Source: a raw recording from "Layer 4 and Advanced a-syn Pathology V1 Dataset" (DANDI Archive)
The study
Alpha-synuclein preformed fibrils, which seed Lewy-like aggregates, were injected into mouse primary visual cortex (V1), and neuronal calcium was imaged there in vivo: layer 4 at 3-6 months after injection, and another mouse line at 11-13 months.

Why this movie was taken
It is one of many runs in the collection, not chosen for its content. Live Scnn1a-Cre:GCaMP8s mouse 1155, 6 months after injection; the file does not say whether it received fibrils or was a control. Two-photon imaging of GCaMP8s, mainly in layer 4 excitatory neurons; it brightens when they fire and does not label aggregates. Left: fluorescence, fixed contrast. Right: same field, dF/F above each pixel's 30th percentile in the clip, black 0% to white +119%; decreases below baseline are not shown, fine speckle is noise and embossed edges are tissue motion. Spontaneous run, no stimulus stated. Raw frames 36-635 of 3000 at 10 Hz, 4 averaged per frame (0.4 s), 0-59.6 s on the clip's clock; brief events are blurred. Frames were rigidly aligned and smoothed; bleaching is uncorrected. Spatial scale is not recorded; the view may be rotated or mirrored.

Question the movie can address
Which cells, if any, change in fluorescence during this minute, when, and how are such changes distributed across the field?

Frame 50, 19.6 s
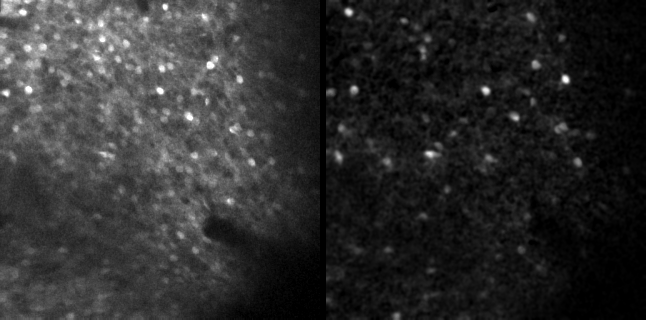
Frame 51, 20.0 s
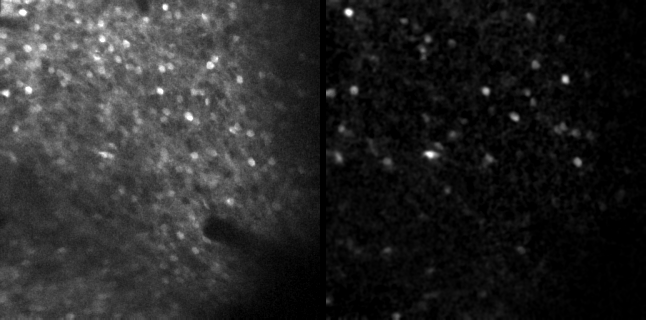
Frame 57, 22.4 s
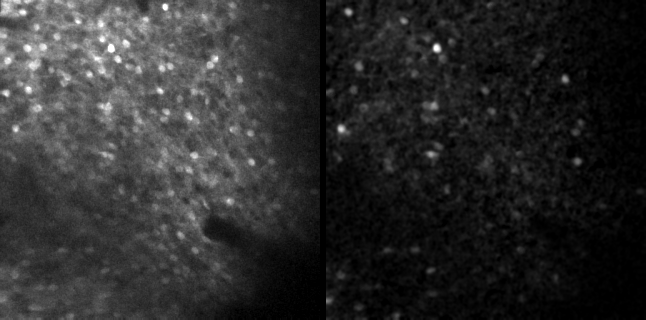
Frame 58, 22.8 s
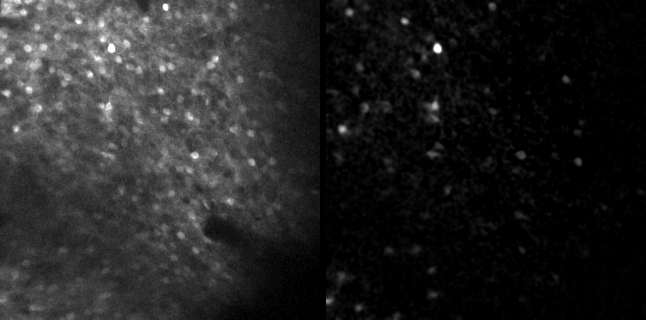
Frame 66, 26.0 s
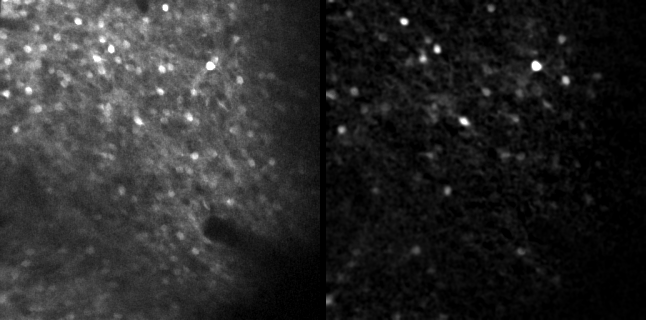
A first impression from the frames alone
The diffuse rises build slowly and collapse quickly, the reverse of a GCaMP transient. Seen: at three peaks the haze builds over about 0.4-0.8 s (19.2-19.6, 21.6-22.4, 27.2-28.0 s) and then largely vanishes in one 0.4 s step (20.0, 22.8, 28.4 s). The 26.4 s peak also ends in one step. Known: a calcium indicator rises fast and decays more slowly, and its own decay limits the fall even if input stops dead. Inference: losing about two-thirds of the height in 0.4 s (note 6) needs an effective time constant near 0.36 s or less with no residual input, which is brief for summed neuropil calcium. Slow axial brain displacement with a quick return, or a blood-volume change, would give this shape more naturally. A shared drive that grows and is cut off by strong inhibition remains possible if neuropil calcium clears that fast. This weakens the notes' preferred reading of brief neuropil input. The 51.2 s event thins over about a second, so the shape is not universal.

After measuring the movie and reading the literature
Background glow sometimes ends abruptly, but not typically
Of 20 rises of the background glow between cells in this movie, 3 built slowly and ended within one 0.4 s frame while 6 did the opposite, so the abrupt endings are real but not typical, and their cause is untested.

What cannot be tested comes first: the cause of the sudden falls. That needs un-averaged 10 Hz frames, a static dye and a z-stack, none of which is available.

Layer 4 neuropil, the mesh of dendrites and axons between cell bodies, glows throughout this spontaneous recording, and the glow varies by several per cent. The first reader saw it build slowly and vanish quickly in one ten-second stretch, the opposite of a calcium indicator, and suspected brain movement or blood.

The rises are there, and two of the five named ones, at 22.4 and 28.0 s, clearly have this shape; the haze drops by 8.6 and 11.4% in one step. The 26.4 s event is borderline, 19.6 s is symmetric and 51.2 s is the reverse. Counting every peak by one rule, 3 of 20 in this movie build slowly and end fast and 6 of 20 do the opposite; over six movies it is 10 against 21 of 98. The shape is therefore a minority, though this stretch is somewhat unusual (p 0.028 after window choice) and its largest fall more so (p 0.005).

Part of the reader's argument survives. Bright somata here show the expected fast-rise asymmetry in 93% of cases, while the haze does not. Simulated calcium signals rarely contain so steep a largest fall unless the half-decay is 0.1 to 0.2 s (0.276 and 0.032 of runs), and none varied as fast as the movie. Somata are slower: 0 of 26 peaks lost two-thirds in one step. Small processes are reported to be faster, but their speed here was not measured. Averaging four frames also makes the apparent fall depend on timing within the bin.

The proposed causes are not shown. Fine structure is as stable across four falls as at ordinary steps, though a small axial shift would escape this test. Quiet cells and dark gaps brighten almost in proportion to the haze, and at 22.8 and 26.8 s static contrast falls by the same fraction; blood absorption, a gain change or shared calcium could each do this. Published occlusion averages about 1%.

A neural share is supported for the uneven part only. In 6 of 6 movies it follows nearby soma onsets, and the link persists 20-35 px from a soma, weakly (r 0.06-0.09). About three-quarters of regional variance is field-wide and unexplained.

Conclusion: probably ordinary neuropil fluctuation of the kind known in V1 (PMC5519560), about 52%, with a few abrupt endings of untested cause. Injection status is unknown, so nothing bears on alpha-synuclein.

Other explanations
(1) Laser/detector gain change in the field-wide part, about 14%. FOR: contrast of quiet structure falls by the same fraction as haze at 22.8 and 26.8 s (-0.088 vs -0.086; -0.061 vs -0.064). AGAINST: less at 20.0 and 28.4 s (-0.031 vs -0.056; -0.061 vs -0.114; noise sd 0.027), and maps are uneven. (2) Haemodynamic occlusion, about 12%. FOR: quiet bright and dark spots scale almost in proportion to local haze (0.98, 0.93; additive prediction 0.61 for bright; 0.89-0.98 and 0.91-1.09 in the other five); GFP occlusion is spatially uneven (PMC12119086). Shared dF/F would look the same. AGAINST: -11.4% in 0.4 s versus about 1% population GFP change at locomotion onset. (3) Axial displacement with quick return, about 10%. FOR: single plane, no z reference. AGAINST: consecutive-frame structure correlation at four falls is ordinary (percentiles 81, 50, 93, 26); x-y shift r 0.14. Control: a structural disruption in rec_16238941 at 22-23.6 s is among that measure's lowest (0.70). Small pure z-shifts are not excluded; no z-shift of known size was available to calibrate it. (4) Shared drive cut off by inhibition, about 6%: fits 22.4 and 28.0 s, untestable here. (5) Mixture of calcium with one of the above, about 6%.

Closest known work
Nearest: PMC5519560 (passages opened): V1 layer 2/3 neuropil fluctuations coherent to at least 200 um, more correlated than cells. Same: broad shared neuropil signal. Differs: visual stimulation, OGB/GCaMP6s, no rise/fall asymmetry in passages read. Left as new: only the abrupt endings of a few events, cause unknown. PMC10060165 (passages opened): jGCaMP8 kinetics, strong neuropil signal, faster transients in small processes; the jGCaMP8s half-decay I could read (198 ms) is from fly. PMC12119086 (passages opened): haemodynamic occlusion in two-photon GFP imaging, layers 2/3 and 5; possible confound. PMC8643497 (passages opened): fibril-injected mice, somatosensory layer 2/3, more spontaneous activity and synchrony. PMC7318612 (abstract only): z-motion correction.

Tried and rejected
X-y registration shift (r 0.14). Structure change at the falls. Purely additive haze over a static scene. Dark-corner gain test: uninformative, region at the display floor. Soma onset counts: 6 at 22.4 s, 3 at 43.2 and 51.2 s, but only 0-2 at the other named peaks, so bright somata do not mark every event. Soma-to-haze leakage as the whole of the local coupling. 'Every event collapses fast': rejected by 19.6, 43.2 and 51.2 s. My earlier view that indicator kinetics easily allow the falls: weakened by a check. Processing: 4-frame averaging can alter the shape, since the same simulated event loses anywhere from 0.01-0.08 up to 0.69-0.75 in one bin at 0.2 s half-decay; it cannot create the whole drop. Rigid alignment should not change the field mean; bright saturation is 0.1% of pixels; the clip is 600 of 3000 raw frames.

